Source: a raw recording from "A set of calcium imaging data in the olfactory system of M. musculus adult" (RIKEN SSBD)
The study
In vivo two-photon GCaMP imaging of the adult mouse olfactory system (sensory neuron cell bodies, their axon terminals in glomeruli, and mitral/tufted cells), comparing activity during nasal airflow and during odors at several dilutions. Most recordings are narrow strips scanned fast enough to follow single sniff cycles.

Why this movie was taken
It is one trial of the odor series, not chosen for its content. A living, tracheotomized mouse expresses GCaMP3 (brighter when calcium rises) in olfactory bulb mitral/tufted cells, inferred to be dendrites in glomeruli. Odor: butyric acid 1:100 (inferred from the file label), for 12 s. Stimulus times are not recorded; onset is inferred at about 55 s. Artificial sniffing, one cycle per 0.6 s (inferred). Both panels show the same 489 x 24 µm strip, 0.66 µm per pixel, enlarged 3x. Top: fluorescence, fixed contrast, gamma 0.8, lightly smoothed. Bottom: dF/F against the 48-53 s mean, 4 µm blur: black no change, red +30%, yellow +80%, white +150% or more, blue -25%, cyan -50%. 255 frames, 0.110 s apart, each the mean of 3 scans, 48.0 to 75.9 s of an 81 s recording. No motion or bleaching correction, so movement, focus drift or bleaching can also change brightness; detector offset is not subtracted.

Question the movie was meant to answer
Does fluorescence change along the strip around the odor period or with the sniff cycle, and if so where, when and in which direction?

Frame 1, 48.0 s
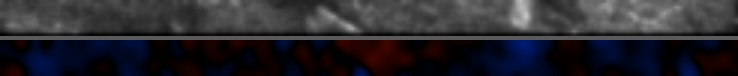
The strip most likely crosses the glomerular layer of the olfactory bulb, where mitral and tufted cells spread dendritic tufts to collect input from olfactory sensory neurons. Each glomerulus is known to receive axons from neurons expressing one odorant receptor. Glutamate from those axons depolarizes the tufts, calcium enters, and GCaMP3 brightens; periglomerular and short-axon cells, and granule cells deeper down, hold the output in check by inhibition, so an odor can excite some glomeruli and suppress others. Sensory neurons also respond to the mechanical force of airflow, so sniffing alone can drive the bulb. Tracheotomy separates breathing from nasal airflow, letting the experimenter set the sniff rhythm and ask what butyric acid adds to it.

At present the tissue is in its pre-odor state. GCaMP3 gives a textured glow, as expected of tangled fine dendrites. One oblique bright profile is probably a thicker dendrite running through the plane, while the brightest, a compact one about 13 µm wide, is more likely a cell body. Calcium sits close to its baseline mean, with only weak patches above and below it and no strongly active region. Those patches could be sniff-phase activity, spontaneous firing, slight movement or noise, which one frame cannot separate. GCaMP3's slow decay will also blunt any modulation at 0.6 s.

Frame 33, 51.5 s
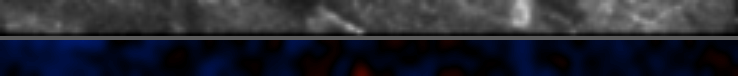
The mitral/tufted dendrites already pulse at the inferred sniff rate before any odor, and one cell adds a slower event of its own. Calcium rises and falls along most of the strip every 0.6 s, with peaks near 48.3, 48.9, 49.5, 50.2, 50.8 and 51.3 s. The swing is about 6% either side of the mean in the bright neuropil beyond the brightest compact profile, about 3-4% in most other neuropil, and only about 1% around the oblique dendrite. Inhalation-coupled GCaMP3 signals before odor are known from mitral/tufted glomeruli [PMC4429559], so airflow-driven sensory firing is the likely cause. Sideways displacement stays below half a micrometre, which makes movement a poor explanation, although a rhythmic focus shift cannot be excluded.

The compact profile has a dimmer centre, so it may be a tufted-cell body with GCaMP3 excluded from the nucleus. It joins the large strip-wide pulse at 49.5 s, then stays roughly 10-20% up through 50.3-51.0 s, across successive sniffs, and is slightly below baseline now. External tufted cells are known to burst spontaneously, and such a burst would open voltage-gated calcium channels. This precedes the inferred odor onset, so butyric acid is probably not the cause.

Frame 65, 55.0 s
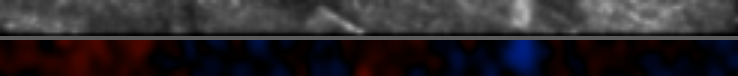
The possible tufted-cell body settles into a quieter state before odor onset while the dendrites around it keep pulsing at the sniff rate. The cell sits slightly below its mean from 51.5 to 52.7 s, returns to about the mean at 53.3 s, then falls to roughly 15-20% below by 54.5-54.7 s and is still about 10% below now. The earlier burst inflated the reference mean, but this dip exceeds the level just after the burst, so that accounts for only part of it. A pause in firing, perhaps from periglomerular inhibition or the cell's own potassium currents, would let calcium be pumped out. Because the sustained drop is confined to one bright profile, a small local focus shift could look the same.

The neuropil holds no direction. It rises and falls by a few percent together along the strip, with peaks about 0.6 s apart up to 54.9 s, so airflow probably still drives a small volley of sensory input at each cycle. The weak rise at one end of the strip now belongs to that rhythm and is not evidence of a butyric acid response.

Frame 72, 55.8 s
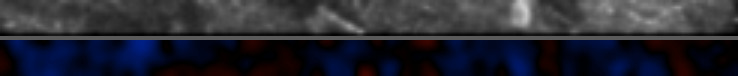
The strip has not yet shown a butyric acid response, although the inferred onset has just passed. No glomerular region holds a rise or a fall: the neuropil dims by up to 10% at 55.2-55.3 s, returns to about its mean or slightly above by 55.5-55.6 s, and is patchily low again now. An odor must still be inhaled, cross the mucus and drive sensory neurons before the tufts depolarize, so either the input has not arrived or it is too weak to see here.

This swing is one more turn of the pre-odor 0.6 s rhythm, with the same size and timing as those before it, so airflow-driven input remains the likely cause. The dip is deepest in the bright neuropil beyond the possible tufted-cell body and in that cell itself, and smaller elsewhere, which fits unequal airflow input better than a uniform shift of the tissue.

That cell stays mostly below its mean, lowest at about 15% below at 55.3 s and near baseline at 55.6 s, so its quiet state is not deepening. Odor inhibition need not be invoked.

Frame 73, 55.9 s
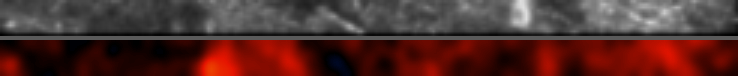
The first candidate odor response has appeared: a stretch of neuropil about 70 µm long, close to the size of a single glomerulus, goes from near baseline to roughly 15-35% above it within one 0.11 s frame, highest at its outer edge. The abrupt boundary fits a glomerular border, so one mitral/tufted tuft territory is probably receiving a synchronous volley of glutamate from its sensory axons, which would depolarize the dendrites and let calcium in through NMDA receptors and voltage-gated channels. This territory had barely pulsed with airflow before, by about 1%, so the jump is far larger than a pre-odor sniff.

Weaker rises of about 10-20% span much of the remaining strip, strongest in the bright neuropil beyond the possible tufted-cell body. These are probably glomerular inputs too, though out-of-focus signal or movement could add to them. The oblique dendrite-like profile beside the active region barely changes and the possible tufted cell rises little, so uniform brightening is unlikely. The timing suits a first effective inhalation of butyric acid, about one sniff after the preceding airflow pulse began; a single frame cannot show whether the rise will last.

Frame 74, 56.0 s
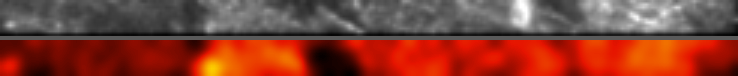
Glomerular input is now recruiting mitral/tufted dendrites along most of the strip. The first responding territory climbs to about 45% above baseline, and to about 65% at its outer edge, so the event is more than one-frame flicker. The bright neuropil beyond the possible tufted cell reaches about 40%, and the neuropil between cell and oblique dendrite about 30%. The bright neuropil rises nearly in step with the first territory, within a frame, so the sensory volley probably arrives almost together and differs mainly in strength.

The possible tufted-cell body joins in a frame later, going from about 5% to nearly 30%, so its quiet state has ended. Neuropil on one side of it jumps from near baseline to about 25-30% at the same moment, so the cell may share that excitation or be contaminated by it. A spike-dependent rise in the soma after the tuft is excited would also fit the delay.

The roughly 35 µm gap around the oblique dendrite stays within about 10% of baseline on average, and the neuropil on the outer side of the first territory rises only 10-20%. That sharp patterning favours calcium entry over a strip-wide focus shift. Whether butyric acid or airflow drives it depends on whether it outlasts this sniff.

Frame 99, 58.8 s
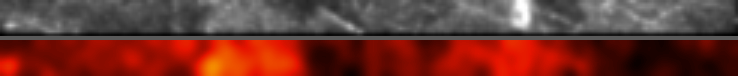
The mitral/tufted response outlasts several inferred sniffs, then weakens while the odor is presumably still on. Pulses about 0.6 s apart ride on it, with peaks near 56.2, 56.8, 57.4, 58.0 and 58.6 s, as if each inhalation renews glutamate release. Calcium in the first territory climbs to about 90% above baseline near 57.4 s, then falls between 58.0 and 58.2 s to about 45% and is about 40% up now. A rise this large lasting over 2 s favours butyric acid over airflow alone, which moved the same tissue only a few percent before.

Regions differ in how they recover. The bright neuropil beyond the possible tufted cell peaks earlier, near 70% at 56.7 s, and is down to about 5% now, although this may be the low point of a pulse. The cell itself reaches nearly 80% at 56.7 s, its largest response so far, and it and its surroundings are still about 25-30% up. Periglomerular inhibition, including GABA-B suppression of sensory axon terminals, could cut some inputs first, as could receptor adaptation or uneven odor delivery. The tissue around the oblique dendrite rises by no more than about 20%, arguing against a large focus shift.

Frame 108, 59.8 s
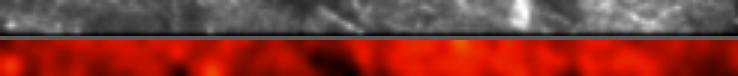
The mitral/tufted response is being redistributed while pulses continue at the sniff rate. The first territory loses its lead, falling from about 40% above baseline at 58.8 s to roughly 20% at 59.4 s and staying near 20% now. The neuropil between the oblique dendrite and the possible tufted cell climbs from 15-20% to about 30%. Adaptation or presynaptic inhibition may be weakening the first glomerulus's input while other tufts stay driven. In other mouse recordings, mitral cell responses to a continuous odor peak at about 2 s and then recede [PMC5719977].

Most of the strip is higher at 59.1-59.2 s, dips at 59.4 s and rises again by 59.8 s, one 0.6 s cycle that fits sniff-gated glutamate release. The bright neuropil beyond the cell swings most, from about 5% to 20%, back to 5% and now to about 27%. The fall within a cycle takes only about 0.2 s, but displacement along the strip is too small to explain it; calcium can also decline toward a level below the pre-odor mean, since airflow was already driving these tufts then. The gap around the oblique dendrite stays within about 10% of baseline.

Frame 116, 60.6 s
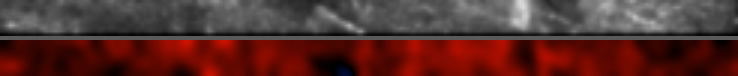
The mitral/tufted dendrites keep pulsing at the sniff rate while the odor is presumably still on. Calcium across most of the strip falls by 60.1 s, recovers to about 25% above baseline at 60.3 s and drops to roughly 10-18% now. Peaks at 59.8 and 60.3 s and troughs near 60.0 and 60.6 s repeat about every 0.6 s, which supports sniff-gated glutamate release on a sustained odor response. The fall takes only one to three frames, nearly everywhere at once. That is brisk for GCaMP3, so a rhythmic focus change may add to it, but the tissue shifts sideways by less than half a micrometre.

The possible tufted cell drops most, from about 26% to 7% after 60.3 s, while the neuropil on both sides stays near 20%. It may have paused under inhibition, or shifted slightly out of focus; the bright neuropil falls nearly as far, from 25% to 10%, so part of the cell's drop is the shared trough. A small patch beside the oblique dendrite dips slightly below baseline, possibly local suppression or displacement of that dendrite. The present low could be another sniff trough, so it does not yet show that the response has ended.

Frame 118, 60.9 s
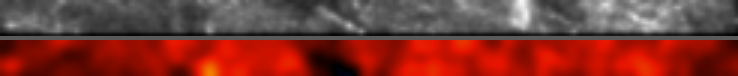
The mitral/tufted dendrites are starting another pulse, so the low at 60.6 s was a sniff trough rather than the end of the response. Calcium rises over two frames to about 25-30% above baseline along much of the strip, roughly 0.6 s after the 60.3 s peak. This fits fresh glutamate release at each inhalation of an odor that is presumably still on.

The regions rise together. The first territory goes from about 15% to 20% at 60.8 s and nearly 30% now, and the bright neuropil beyond the possible tufted cell from about 10% to 18% and then 26%. No order of recruitment is resolved at 0.11 s per frame, as expected if one inhalation reaches their sensory axons together. A spot about 10 µm wide at the first territory's outer edge reaches roughly 45%, perhaps a strongly driven dendritic branch, or a bright structure shifting slightly.

The possible tufted cell recovers to nearly 20%, so its earlier drop was brief and need not reflect lasting inhibition. The oblique dendrite's surroundings stay within about 10% of baseline, which argues against uniform brightening, although a rhythmic focus change could still contribute.

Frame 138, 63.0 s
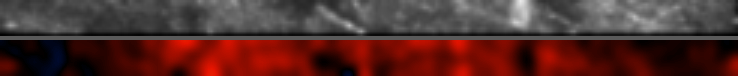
The first territory's mitral/tufted dendrites regain their lead, so their earlier weakening was not lasting adaptation or presynaptic inhibition. Calcium there reaches roughly 60% above baseline at 61.5 s, about 75-80% at the outer-edge spot, while most other neuropil reaches only about 30%. A stronger volley of glutamate, or a dendritic burst spreading through the tuft, could produce this surge; because it stays inside one territory's borders, input or excitability private to that glomerulus is more likely than a stronger inhalation. It fades to about 35% by 62.3 s in steps, with smaller sniff pulses riding on the decline. The edge spot stays brightest through most of the interval, favouring a strongly driven branch over a momentary shift.

The whole strip pulses again near 62.2 and 62.7 s. The neuropil beyond the oblique dendrite reaches about 30%, and the first territory climbs again from about 27% to 35%, so both still follow the sniff although only one had surged. By 63.0 s everything has fallen: the first territory retains about 20%, the possible tufted cell and the bright neuropil about 5%, and patches of the far outer neuropil are slightly below baseline. This may be another sniff trough rather than the response ending.

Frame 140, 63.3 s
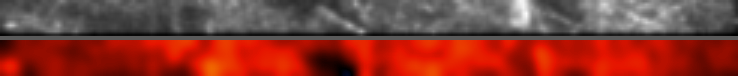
The mitral/tufted dendrites refill with calcium on the next pulse, so the 63.0 s low was a trough, not the end of the response. The rise has lasted two frames and arrives about 0.6 s after the 62.7 s pulse, as expected if each inhalation still delivers enough butyric acid to release glutamate.

The first territory climbs from about 20% to 33% above baseline and the neuropil beyond the oblique dendrite from about 15% to 30%, with the edge spot again strongest at about 45%. The bright neuropil beyond the possible tufted cell changes most, from about 6% to 27%, and its outer flank rises in the same frames. Its large swing on each sniff, already seen before odor, suggests that its input follows airflow especially closely. The cell itself recovers to about 20%, so its low again looks brief.

The patch beside the oblique dendrite stays near or slightly below baseline while its neighbours brighten. Local inhibition is possible, but a small shift of that bright dendrite is equally plausible.

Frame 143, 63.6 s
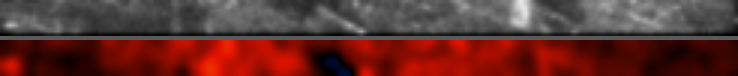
The mitral/tufted dendrites are coming off this pulse, and its unequal decay separates strongly from weakly driven inputs. The first territory peaks around 63.4 s at about 35%, with its edge spot at about 50%, then falls to about 25%. The bright neuropil beyond the possible tufted cell peaks a frame earlier and fades sooner, to about 18% at 63.5 s and only about 8% by 63.6 s, with the far outer neuropil also nearing baseline. Glutamate release has probably lapsed between inhalations, leaving weaker tufts to clear their calcium sooner; inhibition could sharpen that loss. The staggered fall fits local input better than one strip-wide shift, though movement may still contribute.

The possible tufted cell drops only slightly, to about 13%. The patch beside the oblique dendrite lies a few percent below baseline and now runs parallel to it, favouring slight dendrite displacement over local inhibition. At about 0.6 s after the 63.0 s low, this is probably another sniff trough.

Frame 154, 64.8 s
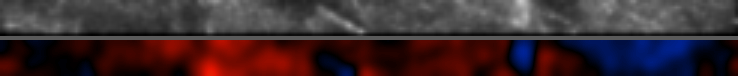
The mitral/tufted dendrites lose excitation along the whole strip, and the weakest-driven part, the bright neuropil beyond the possible tufted cell, slips just below its pre-odor level. A pulse at 63.8-64.0 s lifts that neuropil to about 20% and the first territory to about 33%, confirming the 63.6 s low as a trough. Both then fall by 64.3 s. Around 64.5 s the first territory partly recovers to about 26%, but the bright neuropil barely pulses, staying near baseline. By now the first territory is near 16%, the neuropil beside the oblique dendrite near 7% and the bright neuropil about 10% below baseline.

Every active region has dropped by roughly 15-30 points since 64.0 s, so the undershoot looks like a shared decline reaching the region with least excitation left, rather than an inhibition selective for it. Waning sensory input fits, and because airflow was driving calcium during the reference period, losing that drive could itself take the signal below baseline. Inhibition from periglomerular or short-axon cells remains possible. The possible tufted cell also sinks to about 12% below, partly because its earlier burst inflated the reference. One weak pulse does not establish lasting suppression, and the inferred odor end is still about 2 s away.

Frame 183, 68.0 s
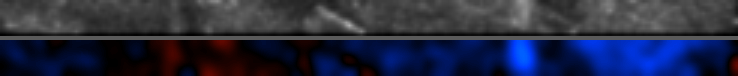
The mitral/tufted dendrites lose their odor-evoked calcium in two stages. First the response wanes while still pulsing every 0.6 s: the first territory holds about 27% above baseline at 65.8 s but only about 10% at 67.4 s. Then, right after a last strip-wide pulse at 67.5-67.6 s, calcium falls within about 0.5 s and the next pulse has not begun. The first territory is now at baseline with patches about 10% up, and much of the strip lies below it. The fall starts about 12 s after the response began at 55.9 s, matching the 12 s exposure, so loss of butyric acid-driven glutamate release is the likeliest cause; inhibition outlasting the odor could push weaker tufts below baseline.

The bright neuropil beyond the possible tufted cell recovers to about 10% above baseline at 65.2 s, so its 64.8 s undershoot was brief. It then swings between baseline and about 10% below before falling to nearly 20% below now, so its excitation had waned before the odor ended. The possible tufted cell declines more steadily, from just above baseline at 65.8 s to nearly 30% below, as if it fires less. The oblique dendrite stays sharp, arguing against a large focus shift.

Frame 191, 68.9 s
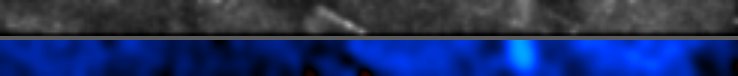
The mitral/tufted dendrites enter a strip-wide state below their pre-odor calcium level, and the sniff pulses almost vanish with it. The pulse due near 68.2 s is missing, and the next, near 68.8 s, is barely a 2-3% ripple in the outer neuropil. Before odor the same tissue pulsed clearly with airflow, so this is more than the end of odor drive: the response to airflow has itself become weaker.

The first territory loses its last patchy rise by 68.3 s and now sits about 8% below baseline. Neuropil between the oblique dendrite and the possible tufted cell falls from 7% to about 18% below, mostly by 68.5 s. The bright neuropil beyond the cell reaches about 24% below. The cell sinks to 35-40% below, well past its pre-odor dip, so the inflated reference cannot account for all of it.

With butyric acid glutamate probably gone, lingering periglomerular or granule-cell inhibition, after-hyperpolarization, or sensory neurons left less responsive to air could silence the activity that had kept resting calcium up. Weaker nasal airflow cannot be excluded, since none was recorded. The tissue around the oblique dendrite also loses nearly 10%, so a small shared dimming is possible, but it cannot explain the much deeper losses elsewhere.

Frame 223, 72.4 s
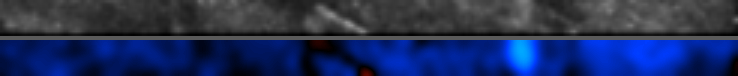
The mitral/tufted dendrites stay below their pre-odor calcium level for another 3.5 s, so the state entered around 68 s is lasting rather than a brief undershoot. Its depth differs by region. The possible tufted-cell body stays 35-40% below and the bright neuropil beyond it about 20-25% below, while the first territory remains only about 5-10% below. The neuropil between the oblique dendrite and the cell begins to recover, from nearly 20% below to about 12-16% from 71.1 s.

Sniff pulses return at 0.6 s intervals but stay small: about 2% either side of the mean in the outer neuropil and about 1% in the bright neuropil, which pulsed by nearly 6% before odor. Airflow therefore still reaches these tufts but drives them less. A low this long outlasts fast GABA-A inhibition from a single volley, so slower processes are more likely: GABA-B signalling, prolonged interneuron firing, or potassium currents left by the odor-driven activity. Adapted sensory neurons or weaker airflow would also shrink the pulses. The cell may have stopped its spontaneous firing.

Slow drift or bleaching could deepen the low, and the oblique dendrite appears displaced by about 1 µm from its pre-odor position, though the neighbouring tissue has shifted less.

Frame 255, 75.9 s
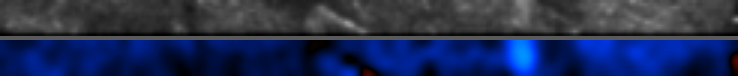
The mitral/tufted dendrites begin a partial, uneven recovery but remain below their pre-odor calcium level about 8 s after the fall. The bright neuropil beyond the possible tufted cell stays a little over 20% below baseline until 74.6 s, then eases to roughly 15-20% below, and its sniff pulses become easier to see again. Slow inhibition or potassium currents may be waning there, letting some airflow-driven and spontaneous firing return; bleaching alone would not reverse. The first territory stays only about 5-10% below, and the outer neuropil still pulses faintly every 0.6 s about a level some 12% below.

The possible tufted-cell body stays about 35% below with no clear recovery. It may have stopped firing, but its pre-odor burst inflated the reference, and a lasting focus shift would look alike. Small persistent rises at the oblique dendrite's lower tip favour slight displacement.

Overall, the strip shows small airflow-paced pulses before odor, a patterned, sniff-paced rise during the presumed odor, then a prolonged low with weakened pulses. Without a no-odor trial, butyric acid is the likely cause but not a proven one.

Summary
Odor-driven sensory axons release glutamate onto mitral/tufted dendrites in glomeruli; calcium enters and GCaMP3 brightens, while local interneurons limit the output. Before odor, most of the neuropil already pulsed every 0.6 s by about 3-6%, probably from airflow alone, and a possible tufted-cell body stayed up between sniffs at 50.3-51.0 s. At 55.9 s a stretch about 70 µm long, possibly one glomerulus's tuft territory, rose 15-35% within a frame, and most of the strip followed within 0.1-0.2 s. This territory reached about 90% near 57.4 s and surged again to 60% at 61.5 s. Tissue around an oblique dendrite responded weakly. The 0.6 s pulses rode on the whole response, as expected if each inhalation renews glutamate release. Excitation waned from about 64 s, with the bright neuropil beyond the possible tufted cell dipping just below baseline at 64.8 s. After a last pulse at 67.6 s, about 12 s after onset, the strip fell below its pre-odor level within a second and its pulses shrank. At 75.9 s recovery was only partial, and absent in the possible tufted cell.

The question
Largely answered. Fluorescence rises from 55.9 s, strongest in the first territory, and falls below baseline from about 68 s. It also changes with the sniff cycle throughout: the 0.6 s rhythm swings by about 3-6% in most neuropil before odor, is somewhat larger during it and falls to about 1-2% afterwards, with no resolved delay along the strip. Sideways movement of the tissue is under half a micrometre within a cycle, and the swing differs between regions and periods, so calcium is the likelier source, though focus changes and the missing airflow trace leave the exact phase unknown. Inhalation-coupled GCaMP3 signals before and during odor have been reported in this layer [PMC4429559]. Three repeats of the same strip and odor show an onset at 55.6-55.7 s, a fall about 12 s later and the same low, which ties the changes to the stimulus schedule. All use butyric acid, so the odor molecule cannot be separated from air-switching without a blank trial.

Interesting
1. The low lasts at least 8 s after odor, differs by region and comes with sniff pulses that are a quarter to a half of their pre-odor size in the strongest pulsing neuropil. Slow inhibition, potassium currents or adapted sensory neurons could explain it. I am fairly confident it is real, because all three repeats show it and start again from a bright baseline, but a drop in nasal airflow after odor would look similar. Airflow recording, blank trials and GABA-B antagonists would decide.

2. The first territory responds about twice as strongly in this trial as in the repeats, which also lack its surge at 61.5 s, while the rest of the strip behaves alike. One glomerulus may vary in gain from trial to trial, through local inhibition or dendritic bursting. Confidence is moderate; many more trials with sensory axon terminals imaged alongside would test whether the input or the dendrites vary.

3. The possible tufted cell is excited by nearly 80%, then ends about 35% below baseline. The same sequence occurs in the repeats, and the cell is bright at the start of each, so permanent bleaching or focus loss is unlikely. It may be a tonically active cell silenced after odor. Confidence is moderate, since focus within a trial is unchecked; targeted electrical recording would decide.

